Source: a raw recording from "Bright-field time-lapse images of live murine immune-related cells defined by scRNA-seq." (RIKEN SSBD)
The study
The depositors filmed single live mouse cells in bright field, then isolated each with an automated cell picker and assigned its type by single-cell RNA sequencing. One set covers three cell lines (T cell, leukemia, hematopoietic progenitor); another covers primary blood CD4+ T, CD8+ T and B cells.

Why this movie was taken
It is one of many single-cell recordings in a collection pairing label-free images with sequencing-defined types, and was not chosen for any event. It shows one cell typed as the leukemia line; the three lines were imaged as a mixture (inferred from the file name). No treatment is recorded; medium, temperature and substrate are unknown. Nikon Ti2-E, 20x objective, one focal plane, greyscale transmitted light; brightness is optical contrast and depends on focus, not a reporter. 30 frames, 1 min apart, 0 to 29 min. The field is 32 x 32 µm, enlarged 4x (bicubic) to 0.08 µm per pixel, with one fixed contrast and no frames dropped or averaged. The crop appears re-centred on the cell in each frame (inferred), so travel cannot be read and surrounding objects may shift.

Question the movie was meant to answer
What do the outline, surface and internal texture of this cell look like over 29 min, and do they change?

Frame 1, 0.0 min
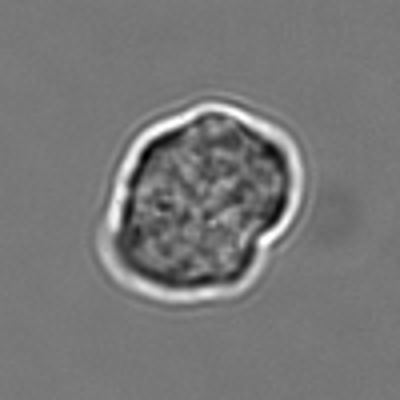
This is a single mouse leukemia-line cell, a blood-lineage blast that normally grows without tissue attachments. In such cells a thin actomyosin cortex under the plasma membrane sets the shape: myosin tension and internal pressure favour rounding, while local actin growth or weak membrane-cortex attachment lets lobes and blebs push out. Inside, blasts usually carry a large nucleus in a narrow rim of cytoplasm with mitochondria and vesicles. No stimulus is recorded, so the movie probes what this cell does unprompted over 29 min, against an identity assigned later by sequencing.

The cell looks intact: a continuous refractile edge encloses dense, finely granular contents that still differ strongly in refractive index from the medium, which argues against lysis. It is about 13–14 µm across and not relaxed into a sphere. One side bulges into a blunt peak, and a sharp notch on the flank sets off a broad lobe with a softer, fainter rim, as though that part lies at a different height. The cortex is therefore probably uneven in tension, from active protrusion or a constriction, though one frame cannot tell a moving lobe from a fixed shape. No nuclear border or condensed chromosomes can be resolved, so cell-cycle stage stays open.

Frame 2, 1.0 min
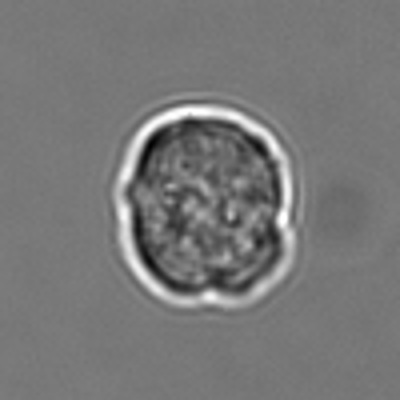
The cell is remodelling its surface within a minute, so at least part of the uneven outline in the first frame was a passing state of the cortex rather than a fixed shape. The blunt peak has given way to a smooth arc, the deep flank notch has become a shallow dent, and a new small cleft indents the cell's lower edge. The soft-rimmed lobe is now a narrower bulge between dent and cleft, and the opposite flank has a slight bump.

The long axis has also swung by roughly 50°, and the dent lies displaced the same way from the old notch, so the cell may partly have turned. Turning within the image plane alone would neither flatten the notch nor cut a new cleft, so some true deformation is likely, perhaps actomyosin tension shifting from patch to patch and pushing cytoplasm into weaker regions. The granular contents no longer resemble the first frame at any orientation, and 1-min sampling cannot separate organelle transport from flow or rolling. The rim stays continuous, with no sign of lysis.

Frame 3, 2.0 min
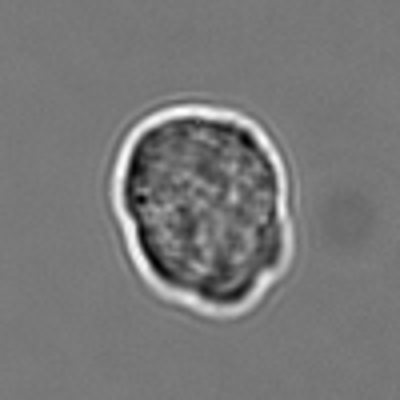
The cell's surface activity is gathered at one end, as expected if the cortex is weaker or more contractile there than elsewhere. The bulge that lay between dent and cleft is replaced by a low side swelling and a blunt lower lobe that projects further, with a sharp notch between them. A shallow concavity lies where the old cleft was, and the flank dent has almost filled. The opposite bump has broadened into a smooth shoulder above a slight dent, while the far end remains a smooth arc.

The granular contents match the previous minute best if turned by about 20°, in the direction that would carry the old cleft toward the sharp notch. The notch may therefore be the old cleft swung round rather than a new fold, and partial turning probably adds to real deformation here. Both swellings have a smoother outer zone beyond the granular interior, and a curved line runs inside the lower lobe. This fits blebs, where membrane lifts off the cortex and fluid enters ahead of organelles, but a fold or edge at another height could look similar. One dark granule now stands out beside the shoulder, either moved there or newly in focus.

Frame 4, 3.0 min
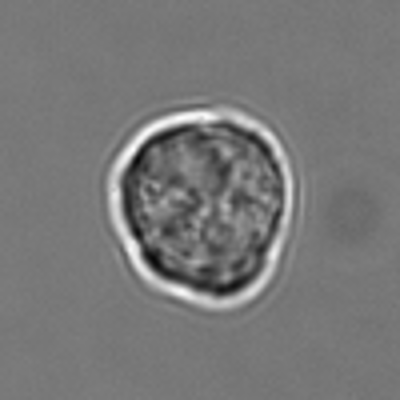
The cell is pulling its active end back in and rounding up, as expected when a contractile cortex re-forms under blebbed membrane and draws it inward. The low side swelling is gone, the sharp notch beside it has smoothed out, and the lower lobe has merged into a broad, blunt end. The cell is about 1 µm shorter along its long axis and slightly wider, so its contents have probably been redistributed rather than lost. In other cells, blebs commonly retract within a minute or two, which fits this pace, though rolling could also hide a lobe.

Rounding is incomplete: the opposite shoulder has sharpened into a blunt corner above a straight flank. Granular texture now reaches closer to the rim at the lower end, and the line inside the lobe is no longer distinct. A smoother patch has appeared in the upper interior, possibly part of the nucleus, but without a clear border. The dark granule no longer stands out, having moved or left focus.

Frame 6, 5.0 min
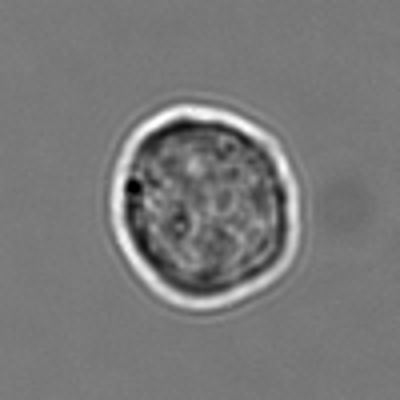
The cell keeps remodelling its cortex, and the rounding seen at 3 min did not continue steadily. By 4 min both flanks bulged above straight sides that converged on a blunt lower lobe, with a small notch beside it. A minute later the notch had filled and the lower end had broadened, while the flank beside it swelled into a blunt corner, leaving a slightly angular outline. Overall size barely changed, so contractile patches are probably redistributing cytoplasm rather than the cell swelling. Deformation now runs around much of the edge, so the earlier idea of one weak end looks too narrow.

Over the last minute a bright spot in the upper interior and a dark-and-bright pair in the mid-interior apparently kept their places as the outline changed, which argues against rolling as the main cause. A round, very dark body about 1 µm across now sits under the rim near the former shoulder. It may be the earlier granule back in focus, perhaps a lipid droplet or dense vesicle, but particles stuck to the surface could look alike.

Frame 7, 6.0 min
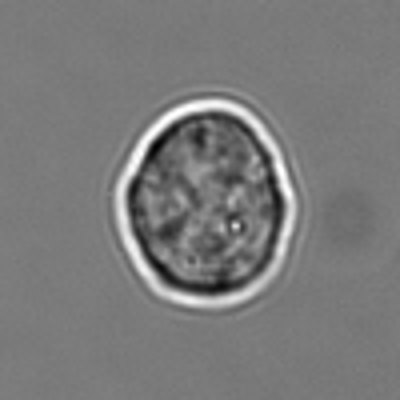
The cell has smoothed its surface into a more even, egg-shaped outline, as if tension were now spread more uniformly around the cortex. The angular shoulders at the upper end have given way to a rounded, slightly narrower dome, and the swollen lower flank has drawn in. Blunt corners remain at mid-height on both sides. The cell is only slightly longer and narrower, so it has probably redistributed cytoplasm rather than changed volume.

The most refractile bodies changed more than the rest of the interior. The very dark body under the rim is gone, the dark-and-bright pair is no longer recognisable, and a compact bright body with a dark surround has appeared in the opposite half. A refractile droplet or vesicle can switch between dark and bright with height, but this one lies about 9 µm from the dark body, so a different body entering focus is likelier. The fine granular pattern around them is still partly recognisable without any turn, which argues against a large roll and leaves transport, local flow or small height changes of single bodies. The continuous rim still suggests an intact cell.

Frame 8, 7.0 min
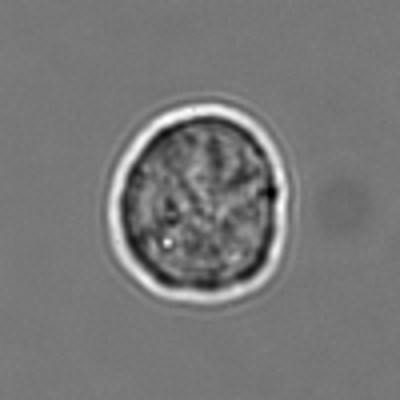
The cell continues to round up, shortening by roughly 0.7 µm along its long axis with little change in width, so its egg shape has become a broader oval. Its mid-height corners have softened, consistent with cortical tension evening out. Rounding remains incomplete: one flank is slightly straightened and dented, and the lower edge has a shallow flat stretch.

The fine granular pattern carries over with no more than about 10° of turn, yet a compact bright body now lies in the other half of the cell. If it is the one seen a minute ago, it shifted about 5 µm relative to the cell. Motor transport or local flow could cover that distance; a roll large enough to carry it should have scrambled the pattern around it. A very dark body about 1 µm across has reappeared under the rim at the dented flank, on the side opposite its 5-min counterpart. Both bodies are now visible together, so the cell has at least two such refractile bodies. Whether the dark body is attached to the surface or lies inside remains open.

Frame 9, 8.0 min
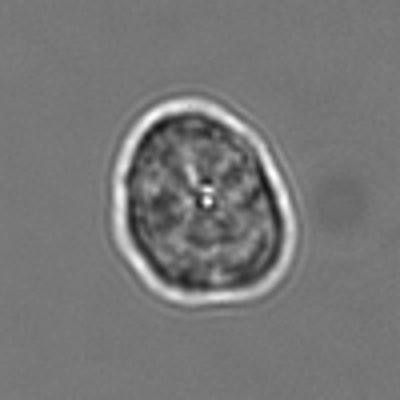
The cell has lost the rounding seen at 7 min and become lopsided again, so an even outline seems to be a passing state rather than its endpoint. The dented flank has straightened into a long slope, the cell bulges below it, and the opposite lower flank is flatter beneath a narrower dome. The cell has lengthened by a little under 1 µm along a newly tilted long axis and narrowed by about 0.6 µm across it, with the same projected area. Contraction along the straightened sides probably pushed cytoplasm toward the ends.

The dark body under the rim has gone, and two bright spots, one with a dark cap, now sit about 1 µm apart near the centre beside a short bright streak. If these are the two earlier bodies, they shifted roughly 4.5 and 5 µm relative to the cell from different sides. The granular pattern around them stays recognisable with at most about 10° of turn, so transport or local flow explains this better than a roll of the whole cell. Their closeness may be only overlap in projection, so contact or fusion cannot be inferred.

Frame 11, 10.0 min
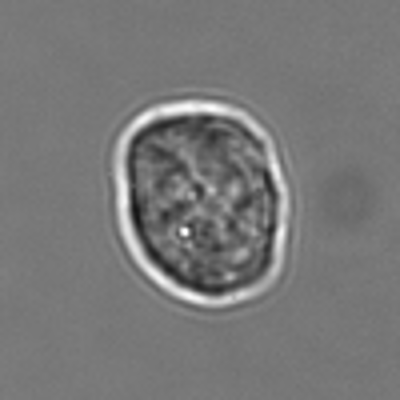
The cell moves its flattened and tapering regions again without settling into a sphere, probably by shifting its contractile balance. By 9 min the bulging lower flank had drawn in, leaving a narrower oval with nearly parallel sides. A minute later the upper end had flattened and broadened, a blunt shoulder and mid-height corner had formed on the formerly sloping flank, and the opposite lower flank tapered. Size changed little, so cytoplasm is probably being redistributed.

The interior is easier to follow here: one compact bright body probably moved about 2 µm, then about 1.5 µm, toward the tapering flank. Its close partner is no longer distinct, and a dark body showed at the rim only at 9 min; whether they are the same is unclear. The granular pattern kept its orientation through both minutes, so the body was probably carried by local flow or transport rather than by the cell turning.

The short streak seen at 8 min appeared as a longer diagonal line at 9 min, and part of a similar line remains. It could be a nuclear groove, though a surface fold would look alike.

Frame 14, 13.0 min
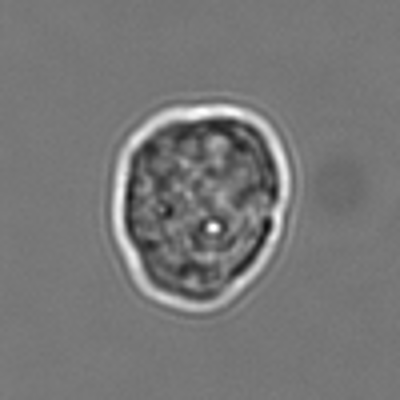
The cell keeps reshaping its outline, and the tapering side has now switched flanks with almost no change in overall size. By 11 min the flattened upper end had risen into a blunt peak beside a shallow dent; a minute later it had subsided into a broad top, while the tapering lower flank became a long slope below a corner. By 13 min that flank had filled out and the opposite lower flank had straightened beneath a small notch. The long axis swung by about 30° in this last minute while the granular contents kept their orientation, so the cell probably deformed, by local contraction displacing cytoplasm, rather than turned.

The compact bright body reversed course, moving about 2 µm inward from the former tapering flank, then shifting only about 1 µm per minute, up and back. Such reversal suggests shape-driven flow more than sustained directed transport. A dark-and-bright cluster sat inside the flank opposite the taper at 11 min and a small dark body lay under the rim there at 12 min, near where one showed at 9 min.

The diagonal line faded, returned at 12 min in a similar orientation, then faded again. A lasting structure passing through focus, perhaps a nuclear groove, could do this, but a recurring surface fold remains possible.

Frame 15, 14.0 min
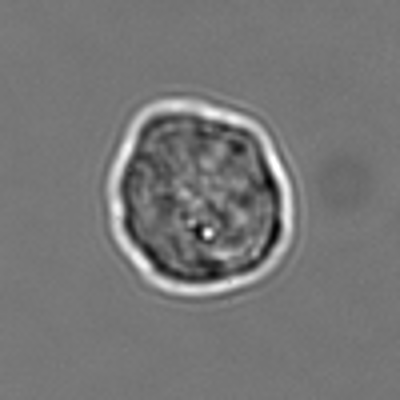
The cell draws in its lower end while bulging elsewhere, so its contractile pattern has probably moved again. The straight lower flank has filled into a rounded bulge and the notch above it is gone, while the lower flank on the other side has become a slope. A broad, blunt lobe now rises at the upper end between two slightly hollowed shoulders. The cell is a little under 1 µm shorter and about 0.5 µm wider, consistent with redistribution at similar volume.

The compact bright body shifted only about 1 µm relative to the outline, and a dark patch inside the upper shoulder roughly kept its place. The granular pattern also kept its orientation, which makes a roll unlikely and favours cortical deformation, though a small tilt remains possible. A fainter dark-and-pale body now lies beside the bright one. It may be the similar body seen deeper in the opposite half at 13 min, moved about 2.5 µm by flow or transport, but contact cannot be judged in projection.

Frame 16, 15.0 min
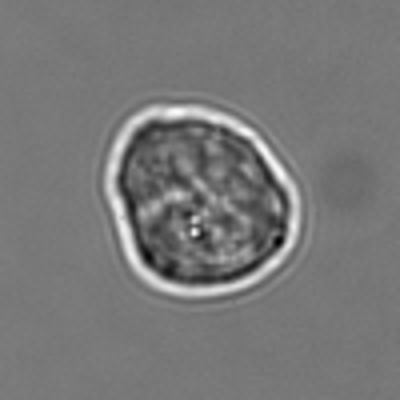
The upper flank next to the former shoulder is now drawn into a long, straight slope, probably because contraction has shifted there. Cytoplasm seems to have been displaced to both ends of that slope: the hollowed shoulder opposite has filled out, and a blunt corner projects at the lower end. A shallow dent remains on the other flank, with a fuller contour below it. The long axis has tilted by about 15° to lie along the slope and lengthened by roughly 0.5 µm, with hardly any change across it, consistent with redistribution at similar volume.

The compact bright body moved only about 1.2 µm relative to the outline, and its paler neighbour lay within about 1–1.6 µm of it in both frames. Their pairing suggests they are carried by the same local flow or linked, though contact is unproven. The upper dark patch is gone and a very dark body has appeared at the projecting corner, about 8 µm away, so a different body entering focus seems likelier than a jump.

A diagonal line is distinct again, beside a pale band; a folded nuclear edge could explain both, but so could surface folds.

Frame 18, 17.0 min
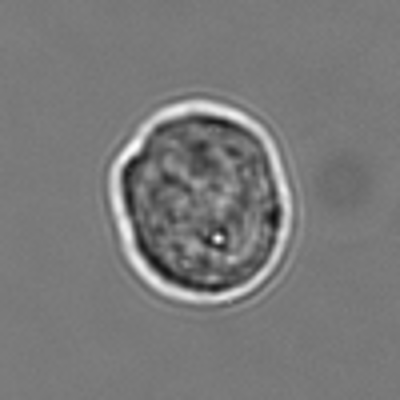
The cell breaks up its long straight slope into several small dents, then smooths most of them out, as if contraction had split into brief patches. By 16 min it was lobed by shallow dents on both flanks, the upper edge and the lower edge. A minute later most had filled, leaving one sharp step beside a blunt corner at the upper shoulder. The cell keeps the same length and width as at 15 min, but its long axis has swung by about 30°. The step may be the upper-edge dent moved about 3 µm, or a new fold.

The granular pattern kept its orientation through both minutes, so the swing came mainly from bulges and dents changing place rather than from the cell turning. Against that background the compact bright body jumped about 4 µm toward one flank, then came back nearly 3 µm, which points to local flow or transport. Its pale neighbour is no longer distinct, which weakens the suggestion that the two are linked. A dark body is again at the rim, about 2 µm from its 15-min place, and the diagonal line has faded.

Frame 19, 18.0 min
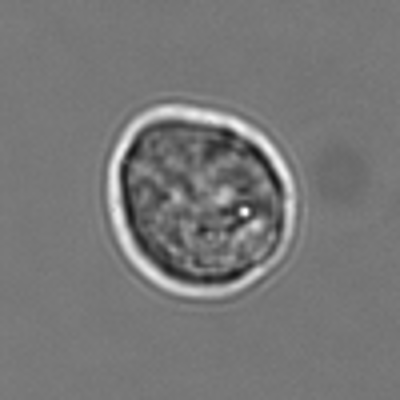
The cell smooths away its upper-shoulder step and takes on a lopsided outline, probably by shifting where its cortex pulls. The indented shoulder is now rounded, the opposite upper flank has become a long slope, and a small dent marks the lower edge. Length and width have hardly changed, but the long axis has swung by about 30°, so its contents were probably redistributed.

The compact bright body moved about 3 µm toward the flank that held the dark rim body, staying at a similar distance from the cell's centre and swinging by roughly 50°. The long axis swung the same way, which alone would suggest that the cell turned in the image plane. The fine granular pattern, however, fits the previous minute best without any turn, so deformation of the surface together with local flow or transport of the body is likelier.

The dark rim body is no longer distinct. A short dark line beside a pale band lies next to the bright body; it may be the recurring diagonal line, but its identity remains uncertain.

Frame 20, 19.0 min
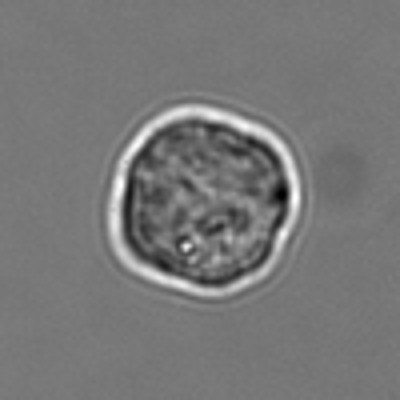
The cell swaps a smooth, lopsided outline for a more angular but less elongated one, shortening by about 0.8 µm and widening by as much with little change in area. The flank the bright body has just left now bulges into a blunt corner with a notch below it. The opposite lower flank has become a straight slope beneath another corner, and a shallow dent marks the upper slope. Local contraction displacing cytoplasm would explain this.

The compact bright body moved about 5.6 µm, its largest step yet, swinging roughly a quarter-turn around the cell's centre while staying about 3.5–4 µm from it. The granular pattern kept its orientation meanwhile, so the cell did not turn with it. The body was probably carried on its own, by motor transport or circulating cytoplasm, at an average of about 0.1 µm per second, which motors reach easily.

A very dark body is distinct again under the rim at the bulging corner, on the flank where one lay at 17 min. It may have only left focus at 18 min, which also fits poorly with a quarter-turn of the whole cell.

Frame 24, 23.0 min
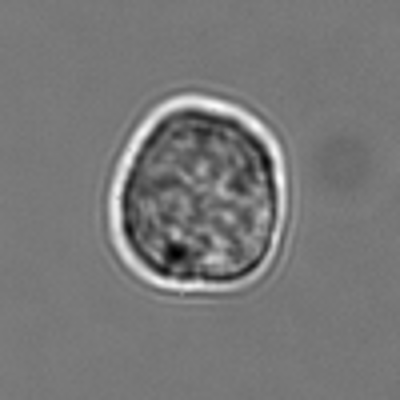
The cell folds its surface into several small dents, then evens it out again into a smooth, narrower egg. A notch at the upper shoulder at 20 min was replaced a minute later by dents on the other shoulder and both flanks. By 22 min these had flattened into an angular outline. The cell ends roughly 0.6 µm narrower and as much longer than at 19 min, which fits tension spreading along its sides while cytoplasm shifts toward the ends.

The very dark rim body stayed on its flank, within about 1 µm, at 20 and 21 min, then was lost. The compact bright body moved about 1.7 µm, paused, then moved about 1.6 µm. Meanwhile the diagonal line reappeared near the centre at 21 min and sharpened to over 6 µm long at 22 min with its slope little changed. The body therefore moved relative to the line without a large in-plane turn, favouring flow or transport and a lasting structure such as a nuclear groove, although a surface fold remains possible.

By 23 min the bright body is gone, the line has faded, the granular pattern no longer matches, and a very dark body lies inside the lower end. The refractile rim looks as sharp as before, so a tilt or local change of height is likelier than a focus drift; whether this dark body is the former rim body or the bright one is unresolved.

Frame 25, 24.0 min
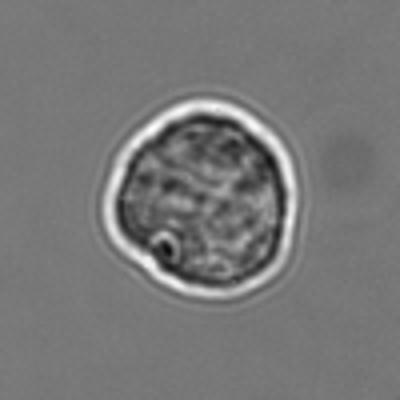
The cell gives up its narrow egg shape and bulges sideways, with its lower flank beside the very dark body now drawn in, probably by local contraction. That flank has pulled in to a shallow dent below a blunt corner, while the upper flanks have become sloping, one with a slight dent. The cell is about 1 µm wider but hardly shorter, so it has probably flattened slightly or tilted; one focal plane cannot exclude swelling. Its granular pattern again resembles that of 21 min, so the altered interior at 23 min was probably a passing tilt or change of height rather than a lasting roll.

The dark body moved only about 1 µm relative to the outline and now lies against the rim at the dent, its inward side wrapped by a bright arc. This makes it likelier to be a rim body, though it lies on a different flank from the one seen at 21 min. The arc could be the edge of a vesicle or a membrane pocket, but a dense droplet or attached particle slightly out of focus would also produce it, so uptake cannot be inferred. Fine diagonal lines again cross the upper-middle interior, though their link to the earlier line is uncertain.

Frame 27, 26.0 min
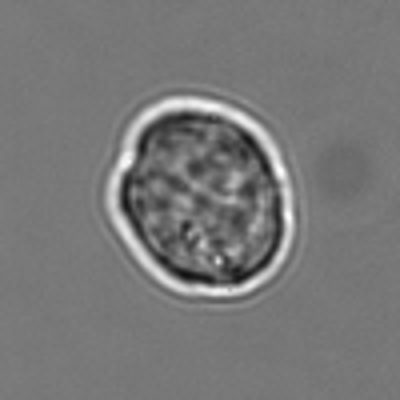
The cell fills the dent in its lower flank and indents the flank above, as if contraction had moved upward, still without settling into a sphere. By 25 min the dent had filled as the upper end narrowed between straight slopes. A minute later the upper end was broad again, with a sharp notch in one former slope and a long straight flank below it. The cell has become about 0.7 µm longer and 0.9 µm narrower at nearly the same area, consistent with cytoplasm being displaced toward its ends. A slighter dent lies opposite the notch, but similar dents have come and gone, so this is no evidence of a division furrow.

The very dark body stayed against the rim as the dent filled, then disappeared, while its bright arc broke into patches. It therefore did not depend on the dent, which weakens the membrane-pocket idea. A compact bright body is now visible near the lower end, about 5–6 µm away; it may be the earlier bright one returning to focus.

The diagonal line is clearer again, with a slope similar to that at 24 min. It points roughly toward the notch, so a surface fold remains as plausible as a nuclear groove.

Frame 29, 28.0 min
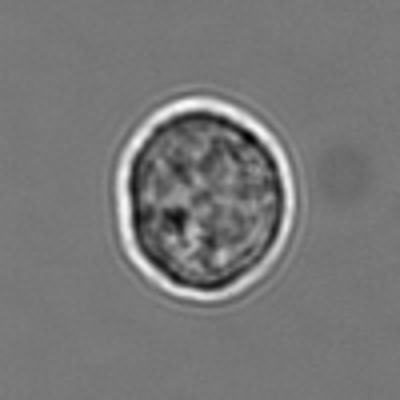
The cell loses its notch and ends as a smoother oval, again by passing through an intermediate shape rather than rounding steadily. By 27 min the sharp notch and the dent opposite had filled, leaving a broad, many-cornered outline. A minute later the corners had softened and the long axis had swung by about 35°, while length and width changed by only 0.1–0.3 µm. The notch's disappearance supports a passing contraction or fold rather than a division furrow.

The outline alone would fit a simple turn of the cell, but the granular pattern kept its orientation, so the surface probably reshaped around contents that stayed put. A pale patch stays within about 1 µm of the compact bright body's 26-min place, probably that body leaving focus, and agrees with this. The diagonal line outlasted the notch, persisting at 27 min as a shorter streak of similar slope, which weakens my link between the two; by 28 min it is indistinct.

A very dark body appeared inside the upper flank only at 27 min. The broader dark patch now lower down lies about 5 µm away, near dark granules already present at 26 min, so it may be that cluster rather than the same body.

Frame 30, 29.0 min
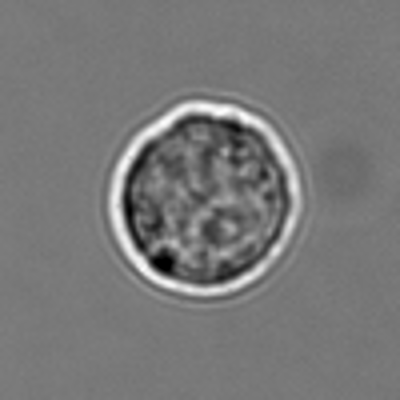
The cell shortens by about 0.7 µm and widens by the same amount, ending nearly circular in projection. Its surface is not relaxed: a small peak has risen at the upper end, between a hollowed shoulder and a tiny notch, and a blunt corner remains on one flank. Tension has probably evened out over most of the cortex while a local patch contracts or bulges, though tilt could also shorten the profile.

A very dark body, about 1.5–2 µm across, lies against the lower rim with a bright arc on its inward side, within about 1 µm of where one lay at 24 min, but now without a dent. This is probably the same rim body back in focus. The previous dark patch lay a little over 3 µm away, and a weaker dark cluster remains closer to its place, so one body moving is not established.

Over 29 min the cell keeps changing shape and internal texture, with an intact rim and no visible division or lysis. Nuclear structure and the rim body's identity stay unresolved.

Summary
This leukemia-line cell behaves as a suspended blast whose shape is probably set by a thin actomyosin cortex: patches that contract would draw the surface in, and incompressible cytoplasm would bulge where the cortex is weaker. At 0 min the cell had a sharp flank notch and a soft-rimmed lobe. The notch shallowed within a minute, bleb-like swellings followed at 2 min, and these were mostly withdrawn by 3 min, the 1–2 min pace reported for bleb retraction (PMC4632591). The outline evened out at 6–7 min and became lopsided again at 8 min. Dents, slopes and corners kept moving around the edge at 10–21 min. A narrow, smooth egg shape at 23 min gave way to a new notch at 26 min, which filled by 27 min. At 29 min the cell was nearly circular except for a small peak. Projected area stayed within about 3% of 140 µm², so contents were probably redistributed rather than lost. After the first minutes the granular pattern usually kept its orientation from one minute to the next, even when the long axis swung by 30° or more, so true deformation explains the shape changes better than rolling. Single refractile bodies moved through it, by up to about 5.6 µm in a minute. The rim stayed continuous, with no visible division or lysis.

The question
The movie answers this largely for the outline and partly for the interior. The outline and surface clearly change: the cell is notched at 0 min, egg-shaped at 6 min, shouldered at 14 min, angular at 19 min and nearly round at 29 min, always within a continuous refractile rim. Its changes are reversible, without steady rounding, though it is on the whole less elongated after 19 min than at 6–18 min. The interior stays densely granular; its pattern is recognisable over one to a few minutes, then fades, with abrupt mismatches at 0–1, 2–3, 19–20 and 22–23 min. Partial matches return soon after the last two, so those were probably brief tilts or changes of height. Partial turning remains likely in the first 2 min. Two other recorded cells of this line differ, one rounder and quieter, one elongated and strongly deforming, so this cell lies between them and no single shape typifies the line. Nuclear structure and cortical tension remain unanswered.

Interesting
1. The cell repeatedly smooths and re-dents, with many features lasting only a minute or two, while its contents mostly do not turn. This could mean contraction wanders around the cortex. I am confident of the shape changes and fairly confident they are not whole-cell rolling, but only moderately of the cause. Filming labelled myosin and F-actin every few seconds in 3D, with and without blebbistatin, would test it.

2. Very dark bodies recur at the rim, on one flank at 2 and 5 min, repeatedly on the opposite flank between 7 and 21 min, and near the lower end at 23–25 and 29 min, sometimes with a bright inner arc. They could be lipid droplets, dense vesicles or attached particles. Recurrence at nearly the same place suggests a body going in and out of focus within each period; one object across all three is uncertain. Z-stacks with lipid, lysosome and membrane dyes would distinguish these.

3. A diagonal line returns with broadly similar slope (9, 12, 15, 21–22 and 24–27 min; within about 30°) while the cell's long axis swings much further, and at 21–22 min the bright body moved relative to it. A nuclear groove is possible, with low confidence, because a surface fold could look alike. A live DNA dye and a membrane dye with optical sectioning would decide.

